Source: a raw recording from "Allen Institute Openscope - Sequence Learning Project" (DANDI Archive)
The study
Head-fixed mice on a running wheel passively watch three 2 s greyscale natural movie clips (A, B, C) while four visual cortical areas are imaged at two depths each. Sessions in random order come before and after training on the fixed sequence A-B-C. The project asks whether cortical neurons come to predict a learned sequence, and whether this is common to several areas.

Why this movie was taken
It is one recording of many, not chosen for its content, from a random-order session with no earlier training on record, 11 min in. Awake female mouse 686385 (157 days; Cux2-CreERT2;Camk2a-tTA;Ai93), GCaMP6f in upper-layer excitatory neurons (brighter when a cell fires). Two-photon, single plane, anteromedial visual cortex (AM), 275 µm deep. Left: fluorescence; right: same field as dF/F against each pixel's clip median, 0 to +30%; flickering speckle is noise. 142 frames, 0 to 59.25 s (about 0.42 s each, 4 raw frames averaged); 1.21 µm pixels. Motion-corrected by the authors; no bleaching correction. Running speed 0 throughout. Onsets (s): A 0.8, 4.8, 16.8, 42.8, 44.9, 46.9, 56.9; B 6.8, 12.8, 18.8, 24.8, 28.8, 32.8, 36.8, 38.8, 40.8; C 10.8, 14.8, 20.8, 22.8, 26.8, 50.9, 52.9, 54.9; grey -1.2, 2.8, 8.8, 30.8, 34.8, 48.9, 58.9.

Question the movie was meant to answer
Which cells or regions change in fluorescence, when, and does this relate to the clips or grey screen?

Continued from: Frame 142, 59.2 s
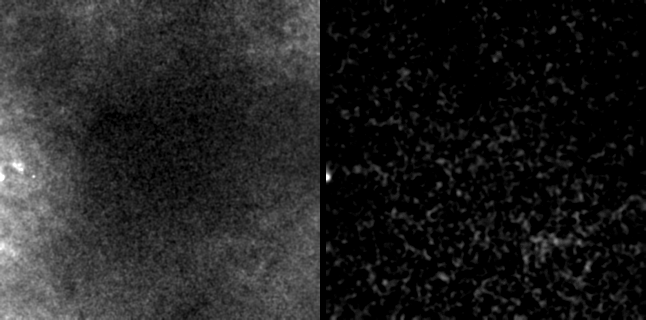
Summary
Layer 2/3 pyramidal neurons in AM fire sparsely: spikes admit calcium, which brightens GCaMP6f and is then cleared. Small, changing groups were active while the mouse sat still. A right-hand neuron was high at 0 s and quiet by 1.7 s. Top-edge and upper-left cells followed at 5.0 and 6.3 s, and a cell near the top stayed active from 8.4 to 12.6 s. An arbor at the left lit up with an inward cell at 17.2 s, and two more cells followed in A at 18.1 to 18.5 s. The right-hand neuron returned at 29.0 s and burst, paused and surged with a neighbour until 31.5 s. It then declined through the next B, leaving a weak tail to about 36.6 s.

After a quiet spell, an edge neuron fired at 40.3 s and showed probable dendrites at 44.1 s. Other left-side cells followed at 46.2 and 47.5 s, and two further right-side cells at 50.0 s and at 53.4 and 55.0 s. A left-edge cell beside the bright-resting one rose at 45.0, 47.1, 48.7 and 58.8 s. Tissue-wide rises and dips, within about 6%, came without sideways movement or a detectable focus change; light, blood or neuropil could cause them.

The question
Mostly no, with one candidate. Most cells changed without a reliable link to clips or grey. The right-hand neuron was active in grey at 0 and 31.5 s and in B at 29.4 s, yet no other B revived it. A lower-left edge spot with a thin process was active in three B clips but also in two A clips.

The exception is the left-edge cell beside the bright-resting one. It rose 1.8 to 2.2 s after onset in the last four of seven A clips, faintly in the second, and not in the first or third; one weaker rise fell in C. The following stimulus was A or grey in those four cases, so the timing follows A, not what came next. Shuffling clip labels rarely gives as good a match (p about 0.01 to 0.03 over all the sites examined), though the time window was chosen after seeing the data. A training recording of the same plane ten days later supports it: the matching position again brightened, at times with dendrites, as A ended and B began, in about half of the repeats. Sequence prediction cannot be tested here.

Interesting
1. The left-edge cell may respond to the end of clip A. In other mice, AM and PM neurons fire in particular segments of a silent movie (PMC10619982), so this would be ordinary movie tuning with variable gain. Confidence is moderate; averaging all A presentations in the session, with the cell fully in the field, would test it.

2. The right-hand neuron and its neighbour, about 30 µm apart, rose, paused and surged together at 29.4 to 31.5 s within a halo. The halo fell faster than the soma, so it is not just that soma's blurred light. Shared input, coupling or nearby neuropil could explain the pairing. Confidence in the pairing is moderate; neuropil-corrected correlations and a z-stack would test it. The soma also stayed raised for about 5 s after its last surge, which low-rate firing, a large calcium load or slow clearance could explain; cell-attached recording would separate these.

3. The edge neuron's branches lost about three quarters of their signal within 0.4 s of 44.1 s, while its soma stayed bright for over a second. Position and texture were unchanged, so fast dendritic clearance is likelier than a focus shift. Confidence is moderate; fast volumetric imaging with a calcium-insensitive red marker would settle it, and would also test what causes the tissue-wide dips.

